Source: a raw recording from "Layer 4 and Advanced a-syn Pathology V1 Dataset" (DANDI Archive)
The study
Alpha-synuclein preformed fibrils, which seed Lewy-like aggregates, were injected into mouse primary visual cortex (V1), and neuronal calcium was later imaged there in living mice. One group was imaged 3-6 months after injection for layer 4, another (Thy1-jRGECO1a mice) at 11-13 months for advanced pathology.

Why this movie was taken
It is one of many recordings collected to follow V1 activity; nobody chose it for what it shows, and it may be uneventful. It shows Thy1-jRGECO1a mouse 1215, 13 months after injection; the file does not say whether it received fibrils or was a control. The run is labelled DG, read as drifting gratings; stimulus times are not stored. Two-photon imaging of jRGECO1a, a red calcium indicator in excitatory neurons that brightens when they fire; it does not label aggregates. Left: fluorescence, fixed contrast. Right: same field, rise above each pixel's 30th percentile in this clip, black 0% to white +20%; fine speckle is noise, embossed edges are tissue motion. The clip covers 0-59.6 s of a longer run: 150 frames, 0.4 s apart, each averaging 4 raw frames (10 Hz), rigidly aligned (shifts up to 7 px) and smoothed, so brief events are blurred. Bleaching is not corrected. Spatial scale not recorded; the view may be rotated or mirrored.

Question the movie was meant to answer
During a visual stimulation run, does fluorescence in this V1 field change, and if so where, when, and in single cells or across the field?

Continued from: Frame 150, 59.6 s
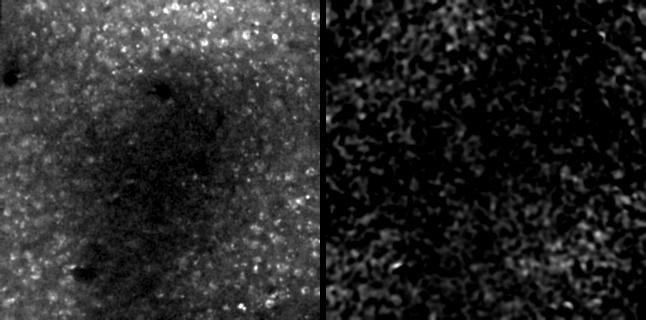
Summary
Excitatory neurons in V1 carry jRGECO1a, which brightens when spiking or synaptic drive raises calcium and fades as calcium is cleared. Here the main signal is shared neuropil fluorescence, from the dendrites and axons of many cells, rather than separate somata. After about 6 s of mostly low signal, the neuropil brightens broadly, peaking near 8.0 s, then more weakly at 11.6 and 15.4 s, and again near 19.2, 21.2 and 23.4 s. Most of the field is low at 24.8-25.2 s, shows shallow lifts around 27.6-28.8 and 31.4 s, and sinks again by 32.8 s. Strong rises return at about 35.2 and 37.2 s. A modest field-wide rise follows at 43.6 s, then a weak one at 46.8 s and local pulses in one lower corner at 47.6 and 51.6 s, before a last episode peaks near 58.0-58.4 s. The strongest rises reach about 4-6% across the field and nearly 10% toward one lower lateral corner. Most subside within 1-2 s. Blur or movement accompanies those near 8, 19, 35, 37 and 58 s, but the rises near 11.6, 15.4, 23.4, 43.6, 47.6 and 51.6 s occur with crisp somata, so calcium very probably contributes.

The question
Largely yes. Fluorescence clearly changes, mainly across the field and unevenly: compare the low field at 25.2 s with the raised neuropil at 18.8 and 37.2 s, and the faint remainder at 59.6 s. The dim centre usually changes least, but it does rise. No soma shows a convincing, sustained response independent of its surroundings; one spot near the centre, high at 0.0 s and subsiding unevenly over the next several seconds, is a weak candidate. Many rises recur about every 4 s, with some extra ones about 2 s in between, as a repeating grating cycle might produce. A similar 4 s component is present in another grating run from this mouse but not in its spontaneous run recorded a month earlier. The 4 s component also remains after allowing for measured motion. Stimulus times are not stored, so this is suggestive rather than proven, and the stronger bouts may still reflect arousal. Brief or small single-cell responses could be missed. Nothing here tests an effect of alpha-synuclein.

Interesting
1. The rises follow a rhythm of about 4 s, grouped into stronger bouts near 8, 19-24 and 35-37 s. In other work V1 neuropil responds to gratings more reliably than single somata and is correlated over at least 200 micrometres (PMC5519560), so stimulus-driven neuropil whose size varies with arousal would fit. I am moderately sure of the rhythm. Stray screen light is unlikely, because a dark vessel-like gap fluctuates much less at this period than the tissue around it. Stimulus times, pupil and running records would settle the cause.

2. The neuropil near one lower lateral corner usually rises most. Later the opposite lower corner pulses almost alone at 47.6 and 51.6 s, with crisp somata. This could reflect retinotopy or changing grating directions recruiting different patches. I am fairly sure of the pattern but unsure of its cause; retinotopic mapping and stimulus order could test it.

3. The cell-rich margin is mostly below its reference early but above it at times later, notably 39.2-45.6 s. This is opposite to bleaching. Its somata also gain contrast over the clip, so slow focus drift is the likelier explanation. My confidence in a biological cause is low; a depth stack could distinguish them.

